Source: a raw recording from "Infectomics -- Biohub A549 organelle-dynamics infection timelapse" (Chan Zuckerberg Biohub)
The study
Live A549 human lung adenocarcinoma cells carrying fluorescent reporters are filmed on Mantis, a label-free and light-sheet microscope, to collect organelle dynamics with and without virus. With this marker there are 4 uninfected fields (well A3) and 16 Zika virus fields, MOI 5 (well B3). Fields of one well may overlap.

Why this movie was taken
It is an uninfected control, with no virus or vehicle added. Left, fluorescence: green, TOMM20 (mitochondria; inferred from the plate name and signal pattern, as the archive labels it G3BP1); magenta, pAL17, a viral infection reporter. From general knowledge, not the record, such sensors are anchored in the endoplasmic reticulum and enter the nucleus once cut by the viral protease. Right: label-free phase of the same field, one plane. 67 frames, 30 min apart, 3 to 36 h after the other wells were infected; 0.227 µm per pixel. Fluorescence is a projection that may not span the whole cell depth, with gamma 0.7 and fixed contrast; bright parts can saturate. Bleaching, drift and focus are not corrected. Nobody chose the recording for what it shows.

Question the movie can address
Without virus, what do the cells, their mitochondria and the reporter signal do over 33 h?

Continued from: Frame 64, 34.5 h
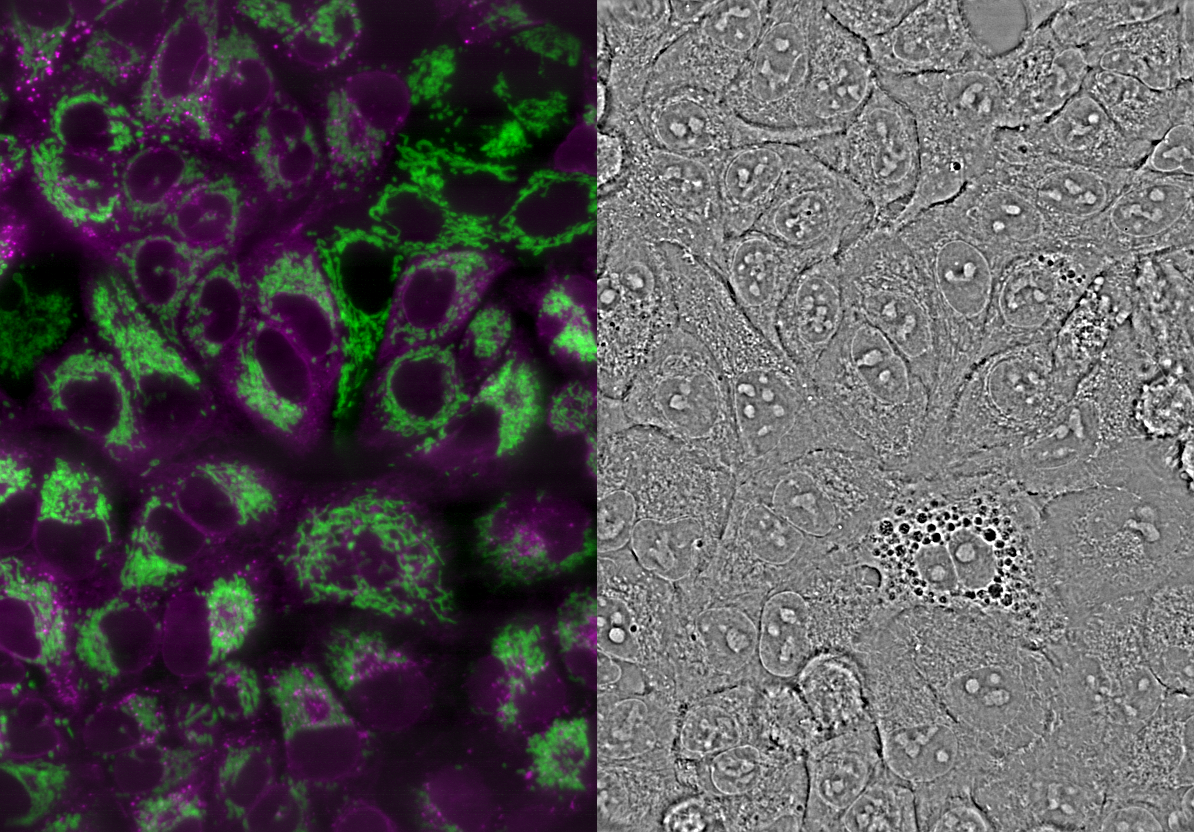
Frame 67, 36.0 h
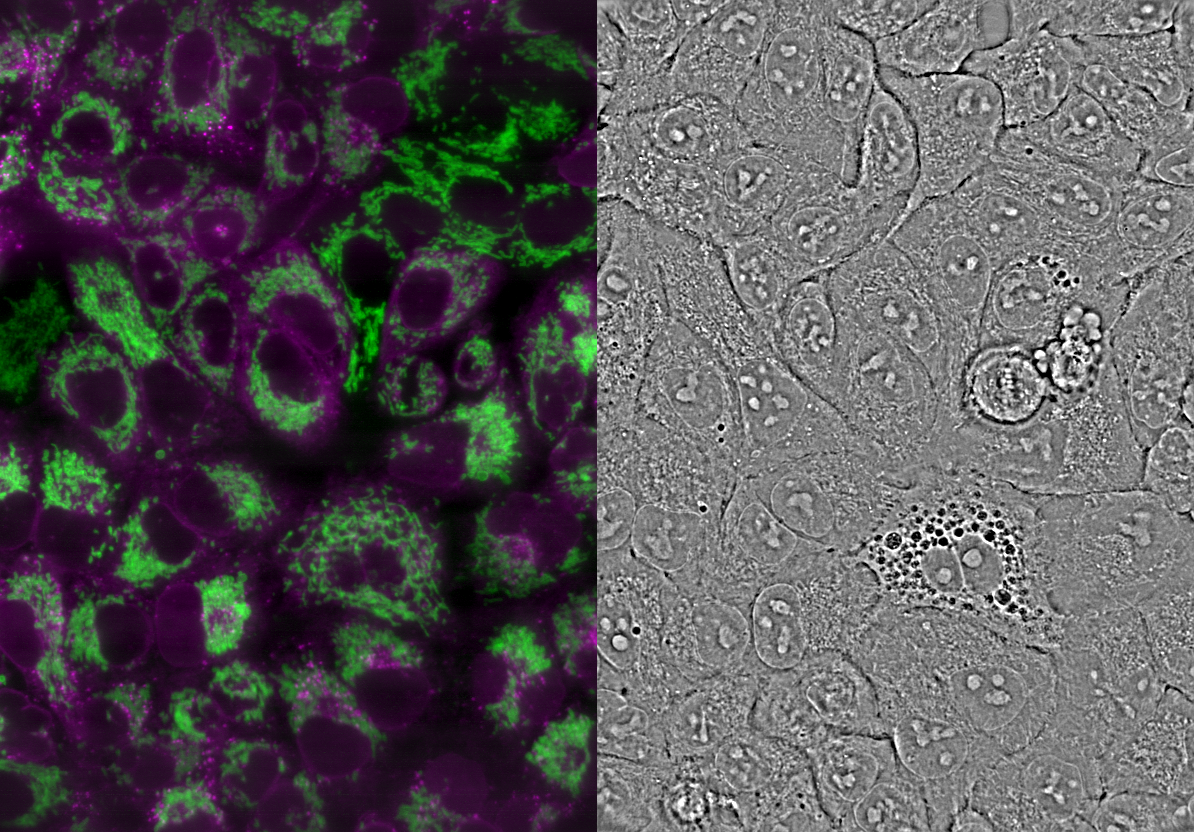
The sheet is still cycling as the film ends. The cell beside the compact body is flat at 34.5 h, its nuclear reporter about half the level of its cytoplasm; it draws in its margin by 35.0 h and is round by 35.5 h. At 36.0 h its shortened mitochondria surround a bar-shaped zone poor in TOMM20 and reporter, probably a metaphase plate seen edge-on. Signal there is only about 0.15 of the cytoplasmic level, although a round cell is thicker, so condensed chromosomes exclude even the modest amount the nucleus held. This supports a mitotic cycle of loss and reloading without virus.

The blebbing lower pair and rounded cells at the right edge spread flat by 36.0 h, so confluence has not stopped proliferation or re-spreading. A granular, refractile body at the lower edge shows no clear TOMM20 of its own and may be a dead cell's remains.

The compact body now extrudes large clear blebs yet keeps TOMM20; cortical detachment is likely, but slow death is still not excluded. The vacuolated cell keeps both nuclear profiles and threaded mitochondria, and never divides in 33 h. It shows that marked vacuolation and a modest nuclear reporter signal can both occur in uninfected cells, so neither alone indicates Zika.

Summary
These uninfected A549 cells keep growing, dividing and spreading: bare substrate falls from about 22% of the field at 3 h to 2% at 20.5 h and under 1% from 28 h. They enter mitosis repeatedly, with the first division at 5.0–6.0 h, clusters at 12.5–14.5 h and 31–34.5 h, and a probable metaphase at 36 h. Dividing cells withdraw their margins, usually but not always round up, split within about an hour and re-spread, mostly within 1–2 h. Their TOMM20-marked threads shorten into fragments that both daughters inherit, then lengthen again, probably through regulated fission (in other cells, Cdk1 acting on Drp1, PMC3542011) and fusion. Bordering cells close the lower gap by 20.5 h and nearly close the top-edge one by 34.5 h, probably by actin-driven spreading.

pAL17 lies over many interphase nuclei from the start, usually more weakly than in the cytoplasm. Dividing cells show reporter-poor chromosomal zones, and expressing daughters regain nuclear signal, while reporter-poor lineages stay dark. One cell with a cleft or double nucleus accumulates vacuoles and never divides. I saw no cell die, though a granular body without clear TOMM20 at the lower edge late on may be a dead cell's remains.

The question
The movie answers this partly. Cell behaviour is clear: the 3.0, 20.5 and 36.0 h frames show the sheet filling, and 14.0 h shows furrowing with mitochondria shared between the halves. Interphase mitochondria mostly remain threaded, though their distribution and length change with division and movement, and at least one cell keeps them in short pieces for hours.

Nuclear-region pAL17 at 3.0 h, and its return in daughters, show that this pattern does not require virus. The clearest case is the lower-right cell that divides while flat: within half an hour, 26.5 to 27.0 h, its dark centre becomes a nucleus nearly as bright as the cytoplasm. Entry as the envelope re-forms is the likely cause. The loading then fades: in the first pair of daughters the nuclear to cytoplasmic ratio is about 0.75–0.9 at 6.5–8 h and about 0.35–0.55 by 30–34 h. Across sampled nuclei the median ratio stays at 0.45–0.71, and at most 6% are clearly brighter than their cytoplasm. In one Zika field of the same plate it rises from about 0.5 to 1.2 at 33 h, when most sampled nuclei outshine the cytoplasm. So a nucleus brighter than its cytoplasm is far more telling than nuclear signal alone; one infected field with few sampled nuclei cannot set a threshold.

Many cells look dimmer in pAL17 by 36.0 h. Two sisters under the same light lost it unequally, about five-fold and less than two-fold in the cytoplasm, so bleaching is probably not the only cause; lower expression or dilution by growth could add to it.

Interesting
1. The cleft-nucleus cell goes from one or two vacuoles at 3.0 h to a dense crown at 36.0 h, yet keeps threaded mitochondria. Altered endosomal traffic linked to cell-cycle arrest is possible. I am confident of the vesicles and the absence of division, not of their identity or any link; other cells with irregular nuclei did divide, and another uninfected field also contains vacuolated cells by 36 h. Dextran uptake, LAMP1 and lipid dyes, a FUCCI reporter and a lower light dose would test this.

2. The central daughters look like one binucleate cell at 20.5 and 26 h, with abutting nuclei inside what seems a shared mitochondrial ring. A boundary running past both nuclei at 14.0 h, and again at 30.0–31.5 h with mitochondria in two opposed crescents, favours two tightly joined cells. A binucleate cell is less likely but not excluded. A membrane marker and photoactivated cytosolic GFP would show whether they share cytoplasm.

3. The compact body retains TOMM20 for 33 h while repeatedly changing shape and blebbing. It could be a small, poorly attached live cell or a slowly dying one; I am unsure. Membrane-potential dye, a caspase reporter and 3D imaging would distinguish these and test engulfment.

